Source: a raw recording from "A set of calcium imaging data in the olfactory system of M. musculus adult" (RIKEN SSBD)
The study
The collection holds in vivo two-photon GCaMP recordings from sensory neurons, their axon terminals in glomeruli, and mitral/tufted cells of adult mice. It was made to compare activity during nasal airflow and during odors at several dilutions.

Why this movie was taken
It is one of many odor trials, not chosen for what it shows. The mouse is tracheotomized, with artificial sniffing (one cycle per 0.6 s, inferred). Mitral/tufted cells, probably dendrites in glomeruli (inferred), express GCaMP3, brighter when calcium rises. The odor is "Hex" (hexanoic acid or hexanal) 1:100, read from the file label, given for 12 s. Stimulus times are not recorded; onset near 55 s is inferred from other trials and unconfirmed here. Both panels show the same 302 x 24 µm strip, 0.66 µm per pixel. Top: fluorescence in gray, lightly smoothed. Bottom: dF/F against the mean of 48-53 s, blurred by 4 µm: black no change, red +30%, yellow +80%, white +150% or more, blue -25%, cyan -50%. Detector offset is not subtracted. The 302 frames, each the mean of 3 scans, are 0.093 s apart and cover 48.0 to 75.9 s of an 81 s recording. Motion and bleaching are not corrected.

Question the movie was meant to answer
Does the calcium signal in this strip change around the odor exposure, and if so where and when?

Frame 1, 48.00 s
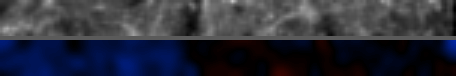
Mitral and tufted cells are the output neurons of the olfactory bulb. Each normally sends one apical dendrite into a single glomerulus, where its tuft receives glutamate from sensory axons that all express the same odorant receptor. Sister cells sharing that input tend to be active together, while periglomerular and other interneurons restrain them. GCaMP3 reports the calcium entering these dendrites with synaptic drive and spikes. Here artificial sniffing draws air through the nose of a tracheotomized mouse, so airflow alone may drive the cells rhythmically; the trial asks what an added odor, "Hex" at 1:100, does to that activity.

The strip shows fine, bright processes in dense neuropil, probably dendritic tufts. A dark, weakly labelled gap divides it into a territory about 120 µm long and a longer one, perhaps neighbouring glomeruli, with the gap a border or a vessel.

The tissue is presumably still before odor. Calcium in the shorter territory sits roughly 5-10% below its own 48-53 s mean almost throughout, and this deficit stops at the gap; the longer territory is near its mean. Such a shared dip suggests co-fluctuating dendrites, possibly between sniff-driven peaks, though one frame cannot establish a rhythm or fully exclude tissue movement.

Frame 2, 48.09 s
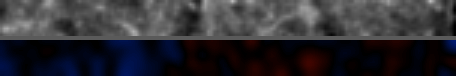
Calcium in the shorter territory is recovering toward its mean within a single 0.09 s step. The near-uniform deficit has more than halved, from about 7% to 3%: dendrites in the part farthest from the gap are within about 2% of baseline, while those nearer the gap still sit roughly 4% low on average and up to 7% low in places. The longer territory gains only scattered weak patches above its mean.

A recovery shared over tens of micrometres is hard to explain by pixel noise alone. It could be the start of a sniff-driven rise, with airflow-evoked glutamate release depolarizing sister dendrites together; GCaMP3 can begin to brighten this quickly, though it decays more slowly. The recognisable processes stay in place, which argues against a large sideways shift but not a small change in focal depth. Two time points cannot show a rhythm; a return of the dip about 0.6 s after the first would support one. The small patches in the longer territory may be only flicker.

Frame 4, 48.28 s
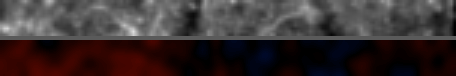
Calcium in the shorter territory has climbed from below its mean to above it, as expected if its dendrites share a burst of synaptic input. At 48.09 s this territory averaged about 3% low. One step later most of it was about 3% above its mean, and by 48.28 s nearly all of it sits roughly 6% high, with its bright processes standing out more strongly.

The longer territory rose by only about 2% at 48.19 s and is again a mix of small positive and negative patches. Its local patch at 48.09 s vanished in one step, supporting flicker. The rise therefore belongs mainly to one side of the gap, perhaps one glomerulus whose receptor neurons respond to airflow.

From trough to here took about 0.28 s, close to half the inferred sniff cycle, but a full cycle is still needed. The processes hold their lateral position; a small focal shift remains possible, though it should not stop at the gap.

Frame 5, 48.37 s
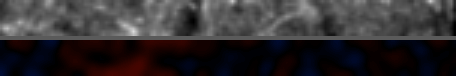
The dendrites of the shorter territory begin to give up their calcium, and not quite evenly. In the third farthest from the gap the roughly 6% rise is gone and calcium sits near its mean, while the dendrites closer to the gap remain about 4% high. The far part also recovered first at 48.09 s, so it may lead the near part in both directions. If so, differently timed tufts, or even two glomeruli, could share this territory.

The difference between the two ends is only about 5%, not far above the frame-to-frame flicker, so one step is weak evidence. GCaMP3 is slow to clear: in beating cardiac cells its fluorescence decays over about 0.2 s (PMC4630588), so a one-step loss of the whole rise at the far end is faster than expected and is probably exaggerated by noise. Averaged over the territory, the fall from 6% to 2% is easier to reconcile with calcium clearance. The processes and the dark gap keep their positions, so sideways movement is an unlikely cause, although a small change in depth cannot be excluded. The longer territory still shows only flicker.

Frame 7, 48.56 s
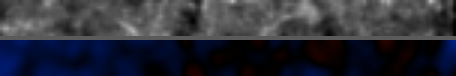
The dendrites of the shorter territory have swung back below their mean, completing roughly one low-high-low cycle. The decline again looks earliest farthest from the gap: at 48.46 s that end was already about 5% low while dendrites beside the gap were near baseline, and by 48.56 s the deficit covers most of the territory at about 5%, slightly less deep than at 48.00 s.

The dip returns about 0.56 s after the first, close to the inferred 0.6 s sniff, as predicted if airflow drives rhythmic glutamate release onto these tufts. Across the territory the fall took about 0.28 s, which fits GCaMP3 decay better than the abrupt local loss at 48.37 s. One cycle is not proof, and the mouse's own breathing could shift the focus at a similar rate, although processes hold their places.

The longer territory mostly flickers; only its dim far edge dips, by about 4-5% for two frames, where dF/F is least reliable.

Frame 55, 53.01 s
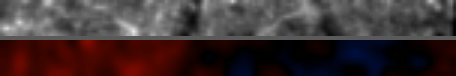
The dendrites of the shorter territory are still cycling with the artificial sniff, and their resting state has not visibly changed in more than four seconds. They peak about 9% above their mean at 52.45 s, fall to a trough about 6% below at 52.73 s, and return to a peak near 9% by 53.01 s. Over the whole stretch the rhythm repeats every 0.60 s, matching the inferred sniff and strengthening the case for airflow-driven glutamate release onto these tufts before the inferred odor onset. In other work, airflow alone drove receptor axons in about half of glomeruli (PMC13116878).

The far-end lead suspected in the first cycle is not upheld: over these cycles the two ends of the territory peak within about 0.01 s of each other.

The longer territory stays weak. Its portion next to the gap is raised by about 4% at 52.63 s, while the shorter territory is already falling; this could be a later-phased glomerulus, but it is barely above flicker. Its far edge swings faintly in step with the shorter territory, by about 5%. The stable processes and the territory-limited swing favour calcium, though rhythmic focal movement could still contribute.

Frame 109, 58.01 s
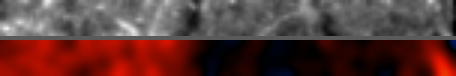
The odor has probably arrived, and two groups of dendrites have answered it differently. At the far edge a slanting process switched on abruptly: its calcium left baseline at 55.14 s and reached about 35% by 55.32 s, roughly as fast as GCaMP3 can report. It has stayed up since and follows the sniff, swinging between about 28% and 45%. It may be a dendrite of another responding glomerulus; its sudden appearance while its neighbours stay in place argues against sideways movement.

The shorter territory joined more slowly. Its sniff peak at 55.51 s was still ordinary, about 9%, but successive peaks then climbed through 20%, 23% and 27% to 29% at 57.83 s, while the trough rose from about 6% below its mean to 10% above. The swing has grown a little, to about 20% from 12-15% before, so most of the change is a sustained rise beneath the rhythm. Odor-evoked glutamate release that outlasts each sniff, with slow GCaMP3 decay, could explain this build-up over several sniffs.

The middle of the strip stays near its mean, which argues against a general brightness change or focal drift. Between it and the edge, calcium is about 6% up since 55.3 s, either a weak response or light spreading from the edge process.

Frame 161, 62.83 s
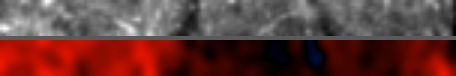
The dendrites of the shorter territory hold a raised, sniff-locked calcium level, so the probable odor drive is sustained with little visible adaptation. Their peaks grew to 34-37% between 58.5 and 61 s and are still about 33%. In the latest cycle they climb from about 11% above the 48-53 s mean (62.37 s) to 33% (62.65 s), faster than they fall again.

The longer territory now looks like two units, so treating it as one was probably wrong. Beyond a second dark cleft, dendrites in its far third stayed about 6% up until roughly 60.6 s and then began to climb, reaching about 8% between peaks and 16-18% at 62.46-62.55 s. They peak about 0.1 s ahead of the shorter territory. This is probably another glomerulus whose receptors respond later into the exposure but earlier in each sniff. In other mice, glutamate release onto mitral and tufted dendrites can build up slowly over repeated inhalations (PMC8059884).

The edge process persists but has weakened, from near 40% to about 27% averaged over a sniff; adaptation is possible, though the tissue has also drifted sideways by about 1 µm.

Between the clefts, dendrites stay at their mean, with no clear inhibition. The sharp borders argue against uniform focal drift.

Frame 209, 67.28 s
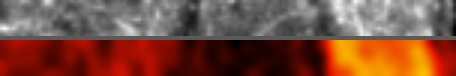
The dendrites beyond the second cleft have become the strongest responders. Their calcium climbed like a staircase, sniff by sniff: peaks of about 27% at 63.2 s, 36% at 64.4 s and 46% at 66.2 s, with the troughs rising too, so most of the gain is sustained. Strengthening glutamate drive to sister dendrites of one late-responding glomerulus would explain the shared rise and its sharp border at the cleft; slow odor build-up or waning inhibition could also produce it. They begin rising again by 67.19 s, about 0.1 s before the shorter territory, supporting the earlier lead.

In this last cycle the rise is steeper, from 39% at 67.09 s to about 55% at 67.28 s. A 12 s odor begun near 55.1 s would be ending just now, so the extra step might mark odor offset, but the gradual climb over several seconds before it cannot.

The shorter territory still cycles, from about 10% to 30%, slightly lower than its best peaks and suggesting mild adaptation. The middle dendrites remain near their mean, about 2% up on average before a slight rise in the latest frame, arguing against general focal drift. The edge process is still about 25-30% up, now outshone by the glomerulus beside it; its earlier onset suggests it belongs to a different unit.

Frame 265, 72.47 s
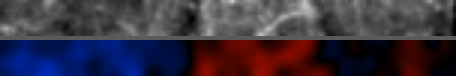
The odor-driven activity surged once more and then ended, and the three territories have settled into different states. In the far glomerulus calcium jumped from about 40-45% to 82% at 67.74 s, held above 70% until 68.3 s, and then fell to about 20% by 69.5 s and to its mean by about 71.5 s, with only a patch near 8% left toward the edge. The surge began about 12 s after the edge process had switched on, so it coincides with the expected odor end. An off-response, release from inhibition, or lingering odor as the line clears could each produce it. The edge process fell over the same seconds.

The middle dendrites, silent until now, rose at the same moment, to 10-20% at 67.6-68.7 s, and still sit about 5-12% up, peaking once per sniff. Release from odor-evoked lateral inhibition is a good candidate. The curved process has brightened with its surroundings rather than sharpened against them, so a focal shift is less likely.

The shorter territory lost its drive from about 68 s, its sniff peaks falling from 26% to 15%, 5% and 1%. It has now dropped past baseline, from about 12% below its mean (71.91-72.01 s) to 4-6% below at its sniff peak (72.19-72.29 s). The swing is also smaller than before odor, so even the airflow response appears depressed. Adapted receptor neurons, presynaptic inhibition of their terminals or lingering inhibition of the tufts could each do this; bleaching alone would not spare the other territories.

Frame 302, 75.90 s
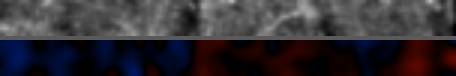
The shorter territory's dendrites still follow the sniff about 8 s after the inferred odor end, but weakly. They fall to about 11% below their mean at 75.53-75.62 s and return to 3% below by 75.90 s, a swing of roughly 8-9%, about two thirds of the usual 12-13% before odor. The troughs lie a few percent lower than the pre-odor ones and the peaks no longer rise above the mean, so both the average calcium level and the response to each airflow pulse are reduced. Adapted receptor neurons or presynaptic inhibition of their terminals would fit. After a longer, 30 s odor in other mice, glomerular odor responses stayed reduced for minutes while responses to nerve stimulation did not, pointing to adaptation in the nose (PMC4585128). Weaker airflow, bleaching or a focal change remain possible.

The middle dendrites have relaxed from about 8% to 3% above their mean. Since the probable odor end they have carried a weak sniff rhythm of about 5%, peaking about 0.2 s after the shorter territory, which suggests real, later-phased input. The far glomerulus is at its mean, except for a persistent patch about 5-10% up near the edge, perhaps residual activity or displacement.

Overall, two territories and the edge process responded during the probable odor period, each on its own schedule, the middle territory rose only around its end, and airflow responsiveness had not fully recovered when the movie stopped.

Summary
Mitral and tufted dendrites collect glutamate from receptor axons within glomeruli, and GCaMP3 reports the resulting calcium. This strip probably crosses three territories plus an edge process. Before odor, the first territory's dendrites followed the artificial sniff every 0.60 s, swinging about 12-13% around their mean, while the others stayed near theirs. The edge process left baseline at 55.14 s and was about 35% up within 0.2 s. The first territory built up over the next few sniffs, cycling between about +10% and +30% by 58 s and peaking at 34-37% between 58.5 and 61 s. The far glomerulus was only about 6% up until 60.6 s, then climbed sniff by sniff to about 45% by 66 s. From 67.2 s it surged to 82% at 67.74 s, and the silent middle territory rose 10-20%. The far glomerulus was down to about 20% by 69.5 s and at baseline by about 71.5 s. The edge process, still about 30% up at 66.5 s, faded over the same seconds. From about 68 s the first territory lost its raised level and ended about 8% below baseline with a smaller sniff response.

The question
Yes, calcium changes around the probable odor exposure, in a different order in each place: edge process (55.1 s), first territory (from about 56 s), far glomerulus (from about 61 s, with a last surge at 67.2 s) and middle territory (from 67.3 s). The stimulus times are unrecorded, but the edge onset agrees with the inferred odor start, and the surge and middle rise come about 12 s later, when a 12 s pulse would end. The three other trials of this series that were compared show the same order, so the pattern is repeatable here. The frames at 53.01, 59.12 and 67.93 s show the contrast best, and 72.47-75.90 s the incomplete recovery. The tissue drifted sideways by only about 1 µm, and sharp borders favour local activity over general focal drift. Percentages are minimum values if the detector offset is positive. No trial without odor was seen, so hexanal or hexanoic acid cannot be separated from a change in airflow.

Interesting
1. Late recruitment and a surge at the expected odor end. The far glomerulus strengthened for seconds, then nearly doubled as the middle territory rose. Glutamate drive to these dendrites can build slowly over inhalations (PMC8059884); the final surge could be an off-response, release from inhibition or lingering odor. Confidence in the timing is high, in the cause low. Vary odor duration with the vapour recorded, image axon terminals too, then block GABA receptors locally.

2. Depressed airflow response. The first territory's sniff swing was still only about two thirds of its pre-odor size, on a lower average level, at the end. Receptor adaptation or presynaptic inhibition of axon terminals could do this; earlier work on odor habituation favours adaptation in the nose (PMC4585128). Confidence is moderate, because focus, bleaching or airflow may have contributed. Image terminals with recorded airflow, blank trials and longer recovery, and test GABA-B block.

3. Different sniff phases. During odor the far glomerulus peaked about 0.1 s before the first territory, and after it the middle territory peaked about 0.2 s later than the first, perhaps reflecting receptor sensitivity or local inhibition. Confidence in the offsets is fairly high, since the other trials repeat them, but sampling is coarse and the cause unknown. Align many sniffs to recorded airflow with faster scanning and a calcium-insensitive label.

